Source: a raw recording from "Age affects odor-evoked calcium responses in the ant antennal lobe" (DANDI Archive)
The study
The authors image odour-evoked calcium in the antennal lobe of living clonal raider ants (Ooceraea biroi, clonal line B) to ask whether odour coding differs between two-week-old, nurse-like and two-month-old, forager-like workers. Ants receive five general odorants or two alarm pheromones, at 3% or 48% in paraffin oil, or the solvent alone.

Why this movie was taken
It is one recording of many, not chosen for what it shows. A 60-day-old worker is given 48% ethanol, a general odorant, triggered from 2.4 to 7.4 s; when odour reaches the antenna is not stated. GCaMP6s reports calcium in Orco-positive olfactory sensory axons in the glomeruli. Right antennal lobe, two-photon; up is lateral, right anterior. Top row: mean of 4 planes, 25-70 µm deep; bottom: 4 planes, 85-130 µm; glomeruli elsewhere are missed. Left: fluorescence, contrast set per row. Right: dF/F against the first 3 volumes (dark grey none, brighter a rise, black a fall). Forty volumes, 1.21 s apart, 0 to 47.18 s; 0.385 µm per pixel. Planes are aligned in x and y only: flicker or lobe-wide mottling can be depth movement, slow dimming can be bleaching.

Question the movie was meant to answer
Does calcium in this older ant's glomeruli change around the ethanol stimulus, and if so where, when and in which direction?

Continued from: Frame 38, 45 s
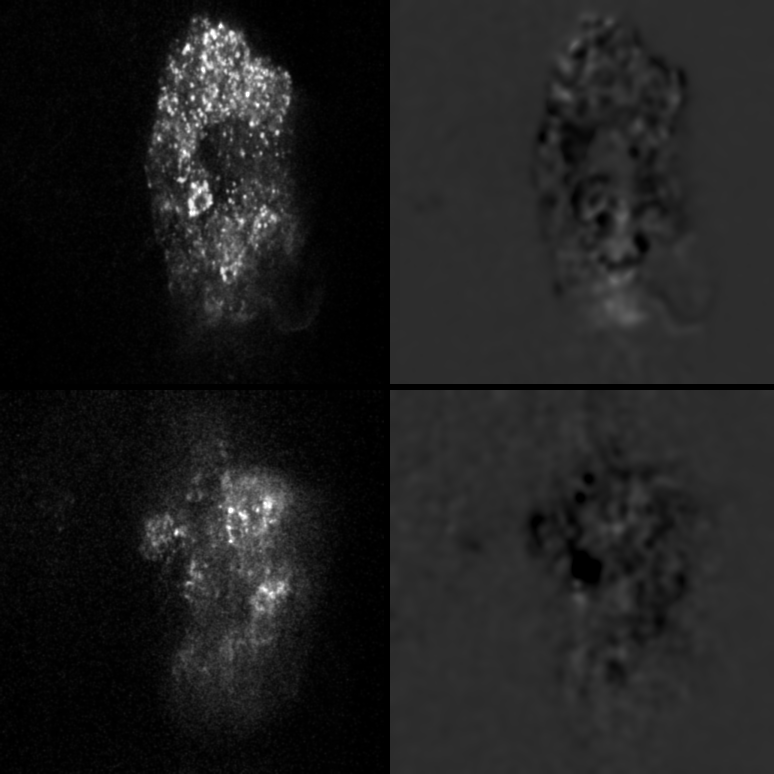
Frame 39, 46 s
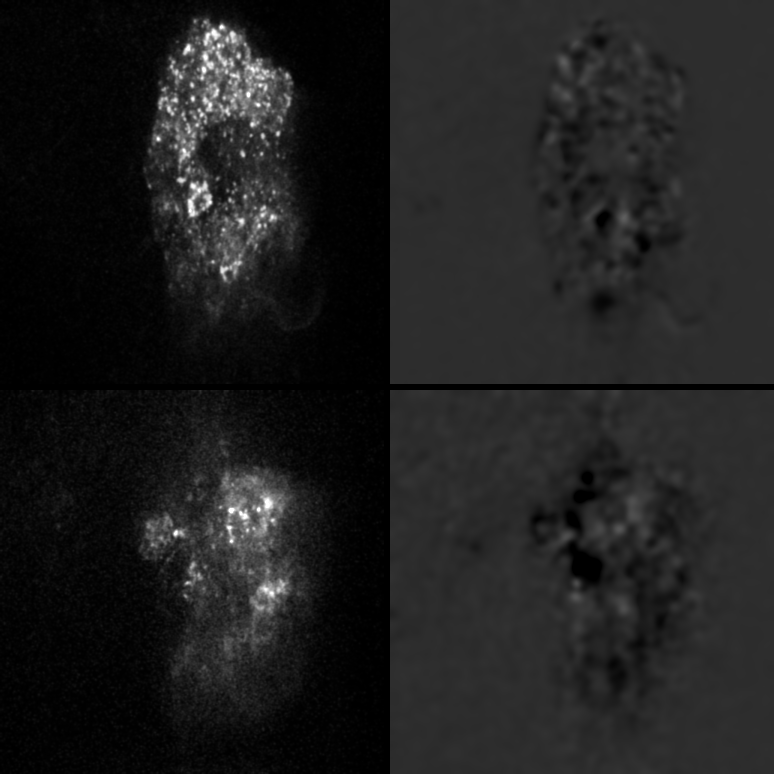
The brain is still moving between depths, while the lateral glomerulus that rose around the ethanol stimulus rests at baseline. The shallow mottling softens further, and with the tissue this close to its starting pattern the lateral ring shows no rise. Its early calcium increase has therefore reversed, rather than leaving the ring permanently displaced.

The medial-tip axons drop from clearly raised at 45 s to below baseline at 46 s, and their faint outlines vanish from the fluorescence. This is the same rise and one-volume undershoot seen at 24 to 25 s, so terminals leaving the planes explain it better than a burst of firing. In the deep lobe, puncta lateral and anterior to the posterior cluster fade into a chain of falls, while the cluster's interior stays near baseline. Shallow axons thus settle as some deep ones are lost, so depths and regions probably shift unevenly. The focus medial to that cluster remains low, which fits a lasting offset or bleaching.

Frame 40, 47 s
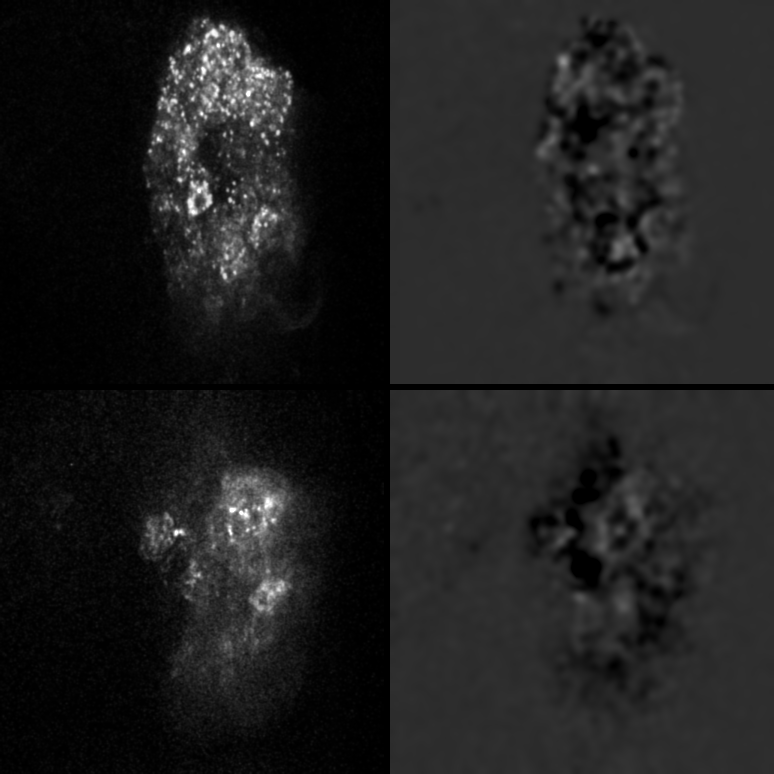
The brain shifts in depth again as the recording ends, with the ethanol-responsive glomerulus still at rest. In one volume, rises and falls intensify together across the shallow lobe. The low posterior patch deepens, a raised core regains its dark rim among the medial terminals, and anteromedial puncta regroup into a curved outline. In the deep lobe, the more medial anterior cluster becomes compact and ring-like. Much the same set appeared at 36 s, which suggests the brain returns to a similar displaced position, as respiratory or muscular movement could produce. In this position the lateral ring lies only about 3% above baseline, against about 40% at 7 to 8 s under a similar displacement, so movement alone does not produce its early rise.

The chain of falls beside the deep posterior cluster and the focus medial to it persist, fitting lasting offset, bleaching or both. Overall, one glomerulus's axons show a convincing, slowly reversing calcium rise around the ethanol stimulus, and inhibition is not established. Weaker responses hidden by movement, or in unimaged glomeruli, remain possible.

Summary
Orco-positive olfactory sensory neurons carry odour signals from the antenna to glomeruli in the antennal lobe. GCaMP6s reports calcium in their axons, so raised firing should brighten particular glomeruli, and reduced firing should dim them. Through 5 s the axons stayed near rest. At 6 s, within the trigger window, the axons of one small lateral shallow glomerulus brightened together, reaching about 40% above baseline at 7 to 8 s. They fell to half that by about 20 s and to baseline by 42 to 46 s. The brain also began shifting in depth at 6 s, scattering small rises and falls across the lobe. Deep posterior axons fell by 10 to 11 s, but unevenly, with separate puncta nearly vanishing by 13 s. Medial-tip axons rose and fell abruptly at 6 to 7, 24 to 25, 33 to 34, 40 to 41 and 45 to 46 s. Similar displaced patterns at 36 and 47 s point to repeated brain movement, with lasting offset or bleaching beneath.

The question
Yes, most probably: calcium rises in the axons of one lateral shallow glomerulus, beginning between 5 and 6 s, peaking near 40% at 7 to 8 s and decaying slowly over the next 30 s. Movement does not explain it. The rise continued smoothly while the mottling came and went, and when the brain took similar displaced positions at 36 and 47 s the ring was only about 11% and 3% up. The same glomerulus rose in the same volume, with nearly the same size and time course, in a second ethanol recording from this ant, but not in its alarm-pheromone recording. Two other older workers given ethanol also brightened a spot in the lateral shallow lobe, though matching glomeruli between ants is uncertain. No widespread response is evident. Deep posterior falls at 10 to 13 s resemble inhibition, yet they broke into rim and puncta, tracked the mottling, and also occurred with the alarm pheromone. Smaller anterior deep rises did not recur with ethanol. Weak responses could be hidden by movement or lie in missed glomeruli, and without the solvent control the rise cannot be assigned to ethanol alone.

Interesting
1. The lateral glomerulus's axons needed about 13 s after the trigger ended to lose half their signal, in both ethanol recordings. GCaMP6s decays with a time constant near 0.7 s in mouse sensory neurons [PMC5898788], so odour may linger, the neurons may keep firing, or calcium may clear slowly. I am fairly sure of the slow decay, unsure of its cause. Measuring odour at the antenna, sensillum recordings and brief pulses would test it.

2. A patch lateral to the glomerulus near the middle holds about a quarter of the signal of the lateral terminals throughout. Similar dim patches in other workers' lobes favour normal anatomy: Orco-negative glomeruli, central neuropil, or a trachea. I am sure it is dim but unsure why. Synapsin, Orco and nuclear staining of the same lobe would distinguish these.

3. Lobe-wide displacement began at 6 s, inside the trigger window. Movement also grew around the trigger in this ant's second ethanol and alarm-pheromone recordings, so it is not specific to ethanol; odour or airflow may provoke muscle or respiratory movement, or the timing may be coincidence. My confidence in movement is high, in an odour link low. Faster volumes with a calcium-insensitive reference fluorophore, muscle recordings and repeated solvent trials would test it.

